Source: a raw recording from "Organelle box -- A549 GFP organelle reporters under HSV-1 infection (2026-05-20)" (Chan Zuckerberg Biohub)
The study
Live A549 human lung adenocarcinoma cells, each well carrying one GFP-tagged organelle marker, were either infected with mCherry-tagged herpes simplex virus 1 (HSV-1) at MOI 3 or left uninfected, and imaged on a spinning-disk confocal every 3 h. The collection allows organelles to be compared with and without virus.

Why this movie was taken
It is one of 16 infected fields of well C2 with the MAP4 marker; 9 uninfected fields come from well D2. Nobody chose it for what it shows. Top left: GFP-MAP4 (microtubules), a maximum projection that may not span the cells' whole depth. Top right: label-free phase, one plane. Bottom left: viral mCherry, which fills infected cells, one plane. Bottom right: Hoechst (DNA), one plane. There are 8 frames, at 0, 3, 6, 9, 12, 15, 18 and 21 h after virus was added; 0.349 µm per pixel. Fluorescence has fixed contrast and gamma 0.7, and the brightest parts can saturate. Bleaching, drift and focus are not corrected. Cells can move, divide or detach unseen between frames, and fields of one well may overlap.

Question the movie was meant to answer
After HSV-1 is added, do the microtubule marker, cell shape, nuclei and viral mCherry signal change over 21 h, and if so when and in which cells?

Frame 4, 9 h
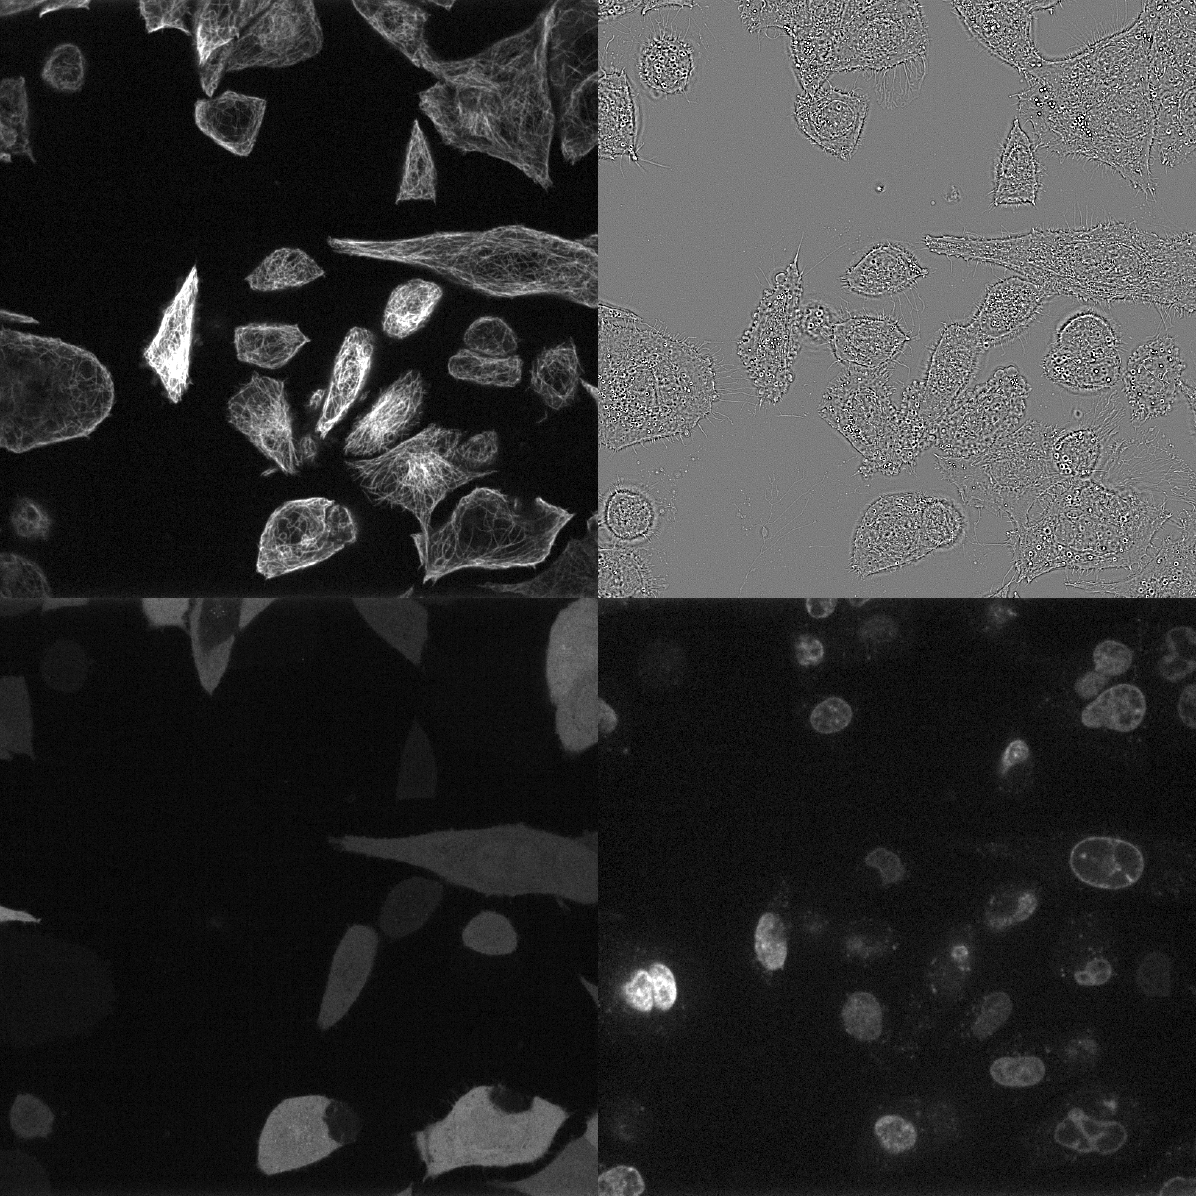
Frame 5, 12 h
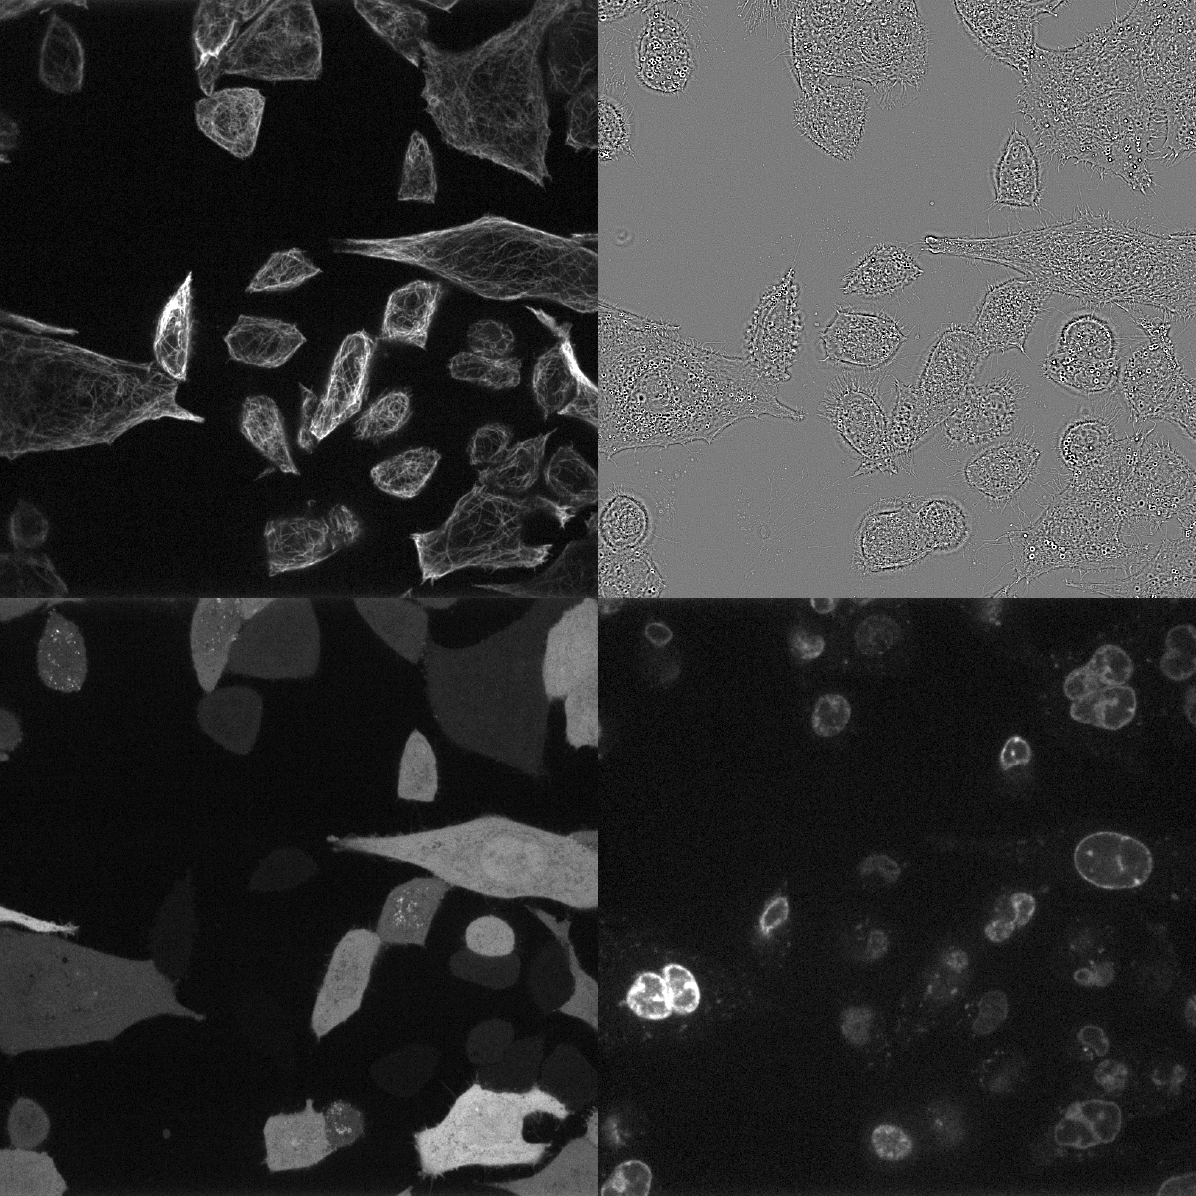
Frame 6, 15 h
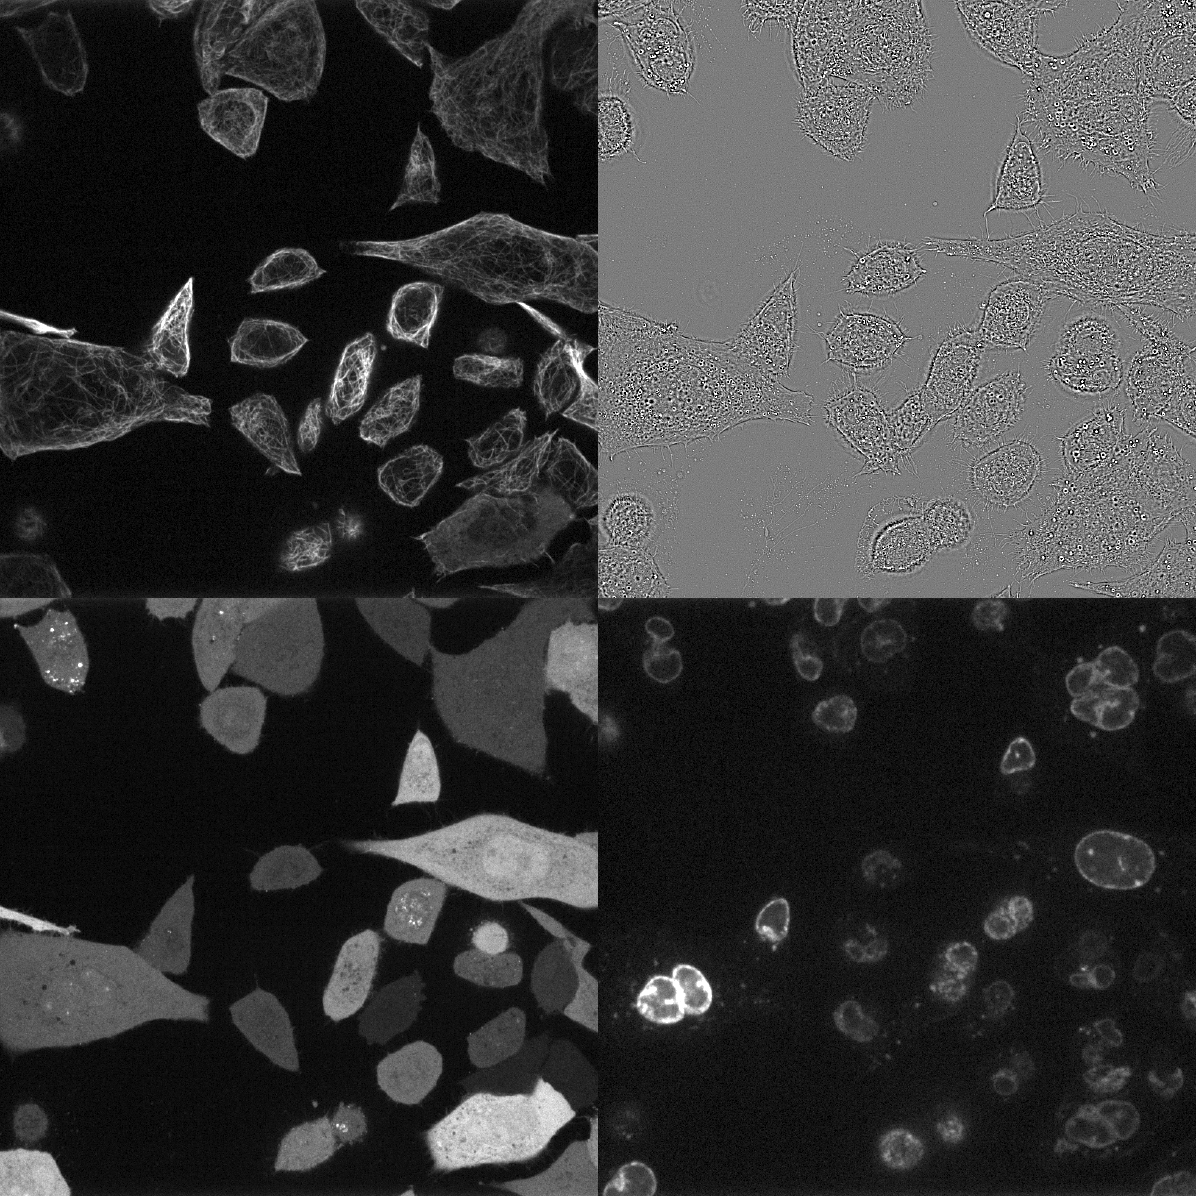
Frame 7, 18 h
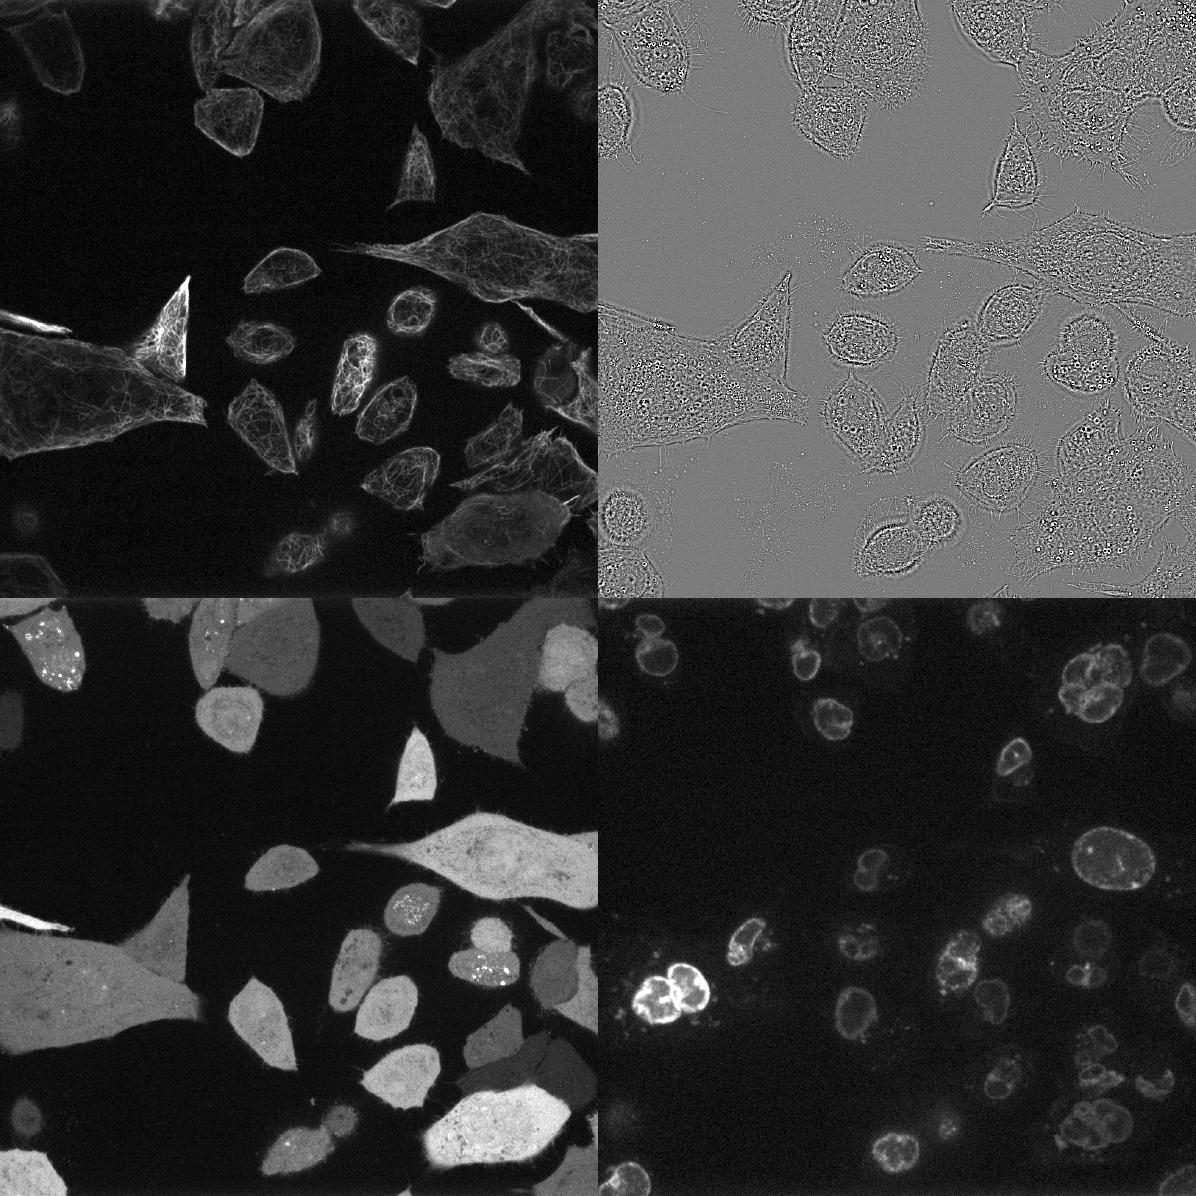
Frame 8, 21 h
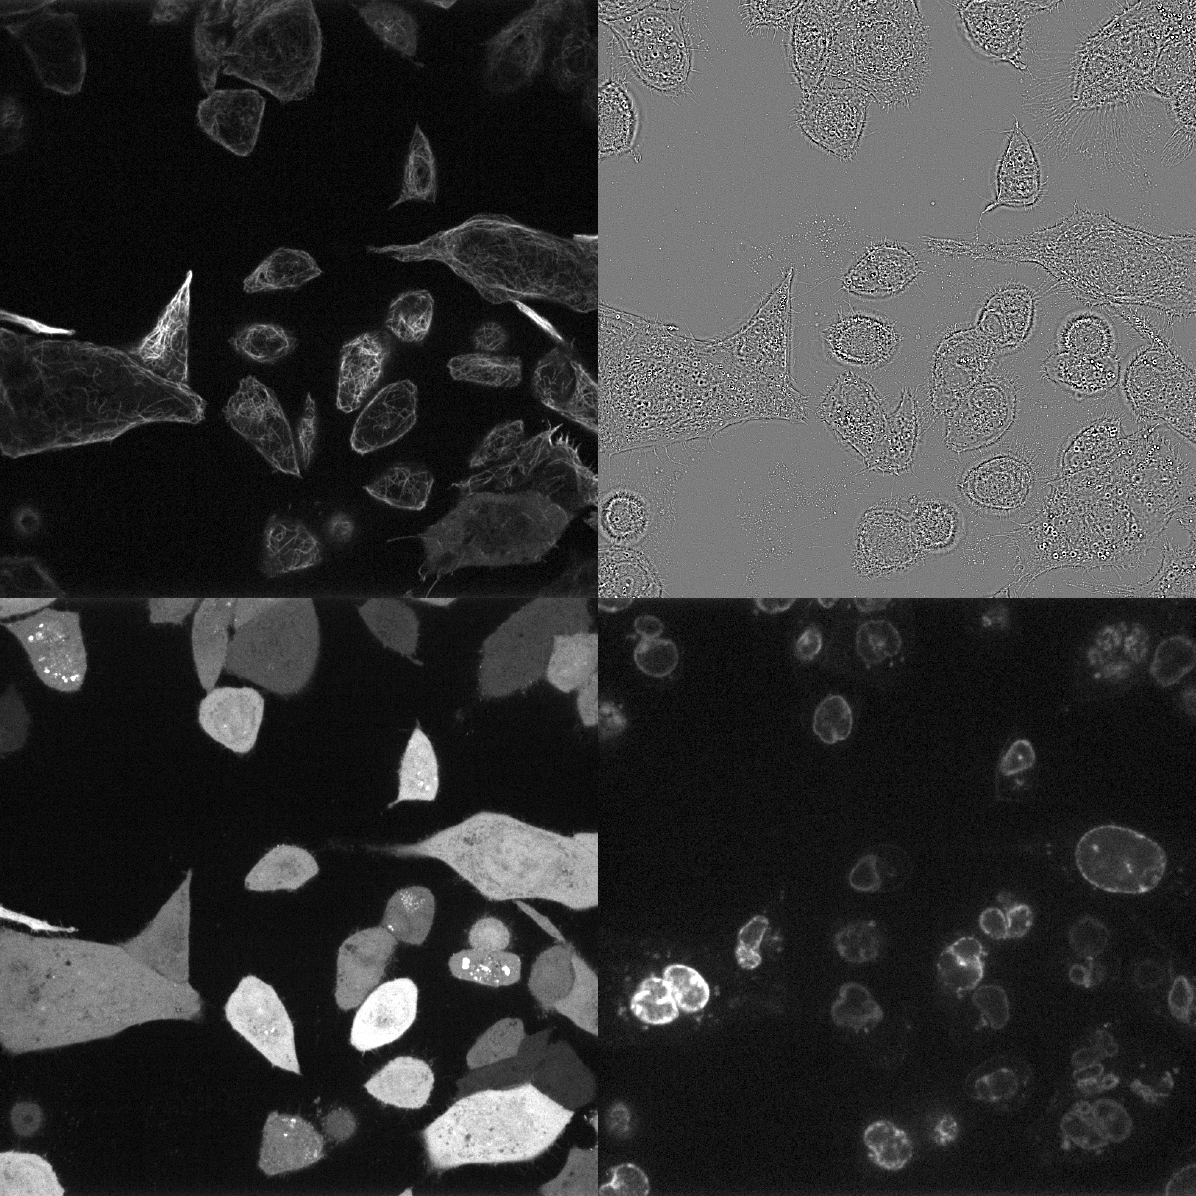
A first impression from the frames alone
An early-positive cell loses in-plane mCherry between 9 and 12 h while later-positive cells keep brightening. Seen: the oval cell is clearly mCherry-positive at 6 h and among the brightest at 9 h. By 12 h it is smaller and clearly dimmer, and it stays dim to 21 h, although a MAP4 mesh and a Hoechst signal remain at its position. The notes tracked it as an early cell but did not report this fall. Inference: the plasma membrane may have leaked the soluble reporter, the protein may have been degraded, or the cell may have rounded out of the single mCherry plane. Broad phase rings around it favour some lifting, while the Hoechst signal argues against complete loss from the plane. If the loss is real, reporter level cannot be read as a one-way clock of infection.

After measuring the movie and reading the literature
Infected cell shrinks; its red signal plateaus
One herpes-infected cell said to lose its red viral reporter between 9 and 12 hours in fact became slightly brighter inside and then levelled off while its outline shrank; it looked dim only because other cells kept brightening.

The decisive test of reporter loss, mCherry summed through the cell volume, cannot be run: the archive holds one mCherry slice. What can be tested is whether the cell dims in that slice, as the first reader said. It does not. It shrinks.

The same cell, with one nucleus and a small round neighbour, can be followed through all later frames. After undoing the display gamma, its core intensity is 26, 67, 82, 83, 83 and 84 at 6, 9, 12, 15, 18 and 21 h. Fixed patches and three threshold masks agree. A simulated 20-50% loss at 12 h would have given a 12/9 h ratio of 0.97-0.61; the observed ratio is 1.22.

Its outline does contract, from 5067 px at 9 h to 2364 at 15 h and back to 3526 at 21 h by watershed, less by threshold masks. Against my reading, the in-plane sum dips by 22-40% at 15-18 h depending on the mask and is still 13-14% down at 21 h; whole-mask threshold medians dip 4-6% from 12 to 15 h. A taller cell cut by one plane would be expected to do this, but that is inference, and concentration by shrinkage could hide a modest loss.

It looks dimmer because others climb: its rank falls from 1 of 5 to 17 of 30 segmented cells, and the other early cell goes from 21 to 196. Fixed contrast and a single slice thus make a shrinking, steady cell look like a fading one.

In four infected fields, 0 of 33 linked cells fell by more than 10% from 9 to 12 h (46 unlinked or border cells untested), and 0 of 32 complete 12-21 h tracks ended more than 10% lower. Seven links at other intervals did fall, at least one probably a linking error. A lower sum with maintained intensity occurred in 23 of 211 intervals, always with an area loss over 10%. A plateau is uncommon: 2 of 32 tracks, including this cell. All fields share one well. The uninfected field opened had no mCherry objects.

No paper accompanies the record. The nearest opened work, PMC5676043, reports about 10% of HSV-1-infected cells slowing or stopping reporter expression, largely after division; ICP4-YFP also reaches a steady level, and HSV-1 shape change begins at 8-10 h in HeLa cells. What remains is one more plateauing, retracting cell, cause untested.

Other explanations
1. Membrane leak of soluble mCherry, about 3%. For: late infection, sum dips. Against: interior intensity rises 22% and holds for 9 h. No dye test possible.

2. Degradation exceeding synthesis, about 4%. For: plateau while 30 of 32 complete tracks rose more than 10%; lower sum. Against: concentration does not fall and the sum partly recovers. Volume not measurable.

3. Lifting out of the mCherry plane as a cause of dimming, under 5%: core brightness does not fall. As a reason for the smaller section and sum it is likely and belongs to the preferred explanation.

4. A different cell at 12 h, about 2%. For: unseen 3 h gap. Against: same place, neighbour, nucleus and intensity.

5. Bleaching or display. Gamma was inverted. Bleaching specific to this cell cannot be excluded as a contributor to the plateau, but the other early cell keeps rising, 70 to 196.

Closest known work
NEAREST, PMC5676043 (opened): in HSV-1-infected H1299 cells, CFP concentration rises at very variable slopes; in about 10% expression slows or stops, largely explained by division after onset. Same: a positive cell whose reporter stops rising. Differs: CFP, 12 h; no division seen in our cell, though a 3 h gap could hide events. Left as new: only one more example, in a retracting A549 cell.

PMC7326776 (opened): ICP4-YFP in ARPE-19 cells peaks near 8 h and settles at a steady level. Differs: autoregulated fusion protein.

PMC5671993 (opened): mCherry onset varies by more than 3 h between Vero cells at MOI 5. Differs: nuclear mCherry, 12 h.

PMC6249643 (opened): HSV-1-GFP HeLa cells show cytopathic change from 8-10 h. Differs: refractive-index imaging.

PMC10901367 (opened): heterogeneous reporter onset in drops.

PMC12153267 (not opened, listed): late-protein level against progeny yield.

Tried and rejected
- Low-threshold mask merged the target with its round neighbour; replaced by watershed and neighbour-excluding masks.
- Search for real falls: 7 links fell more than 10% in whole-mask median, none at 9-12 h. At least one (C2_14 at 552,352; area 2734→4865, median 75.7→31.5, overlap 0.51) looks like a linking error. The others were not individually checked, except the next, so brief falls elsewhere are not excluded.
- Elongated main-field cell at (354,373): whole-mask fall of 23% from 15 to 18 h, but core 95→90→96. Its threshold sum merged neighbours and was discarded.
- Small round neighbour: patch falls 74→58→55 from 15 to 21 h; it contains puncta, so it is not evidence of leakage.

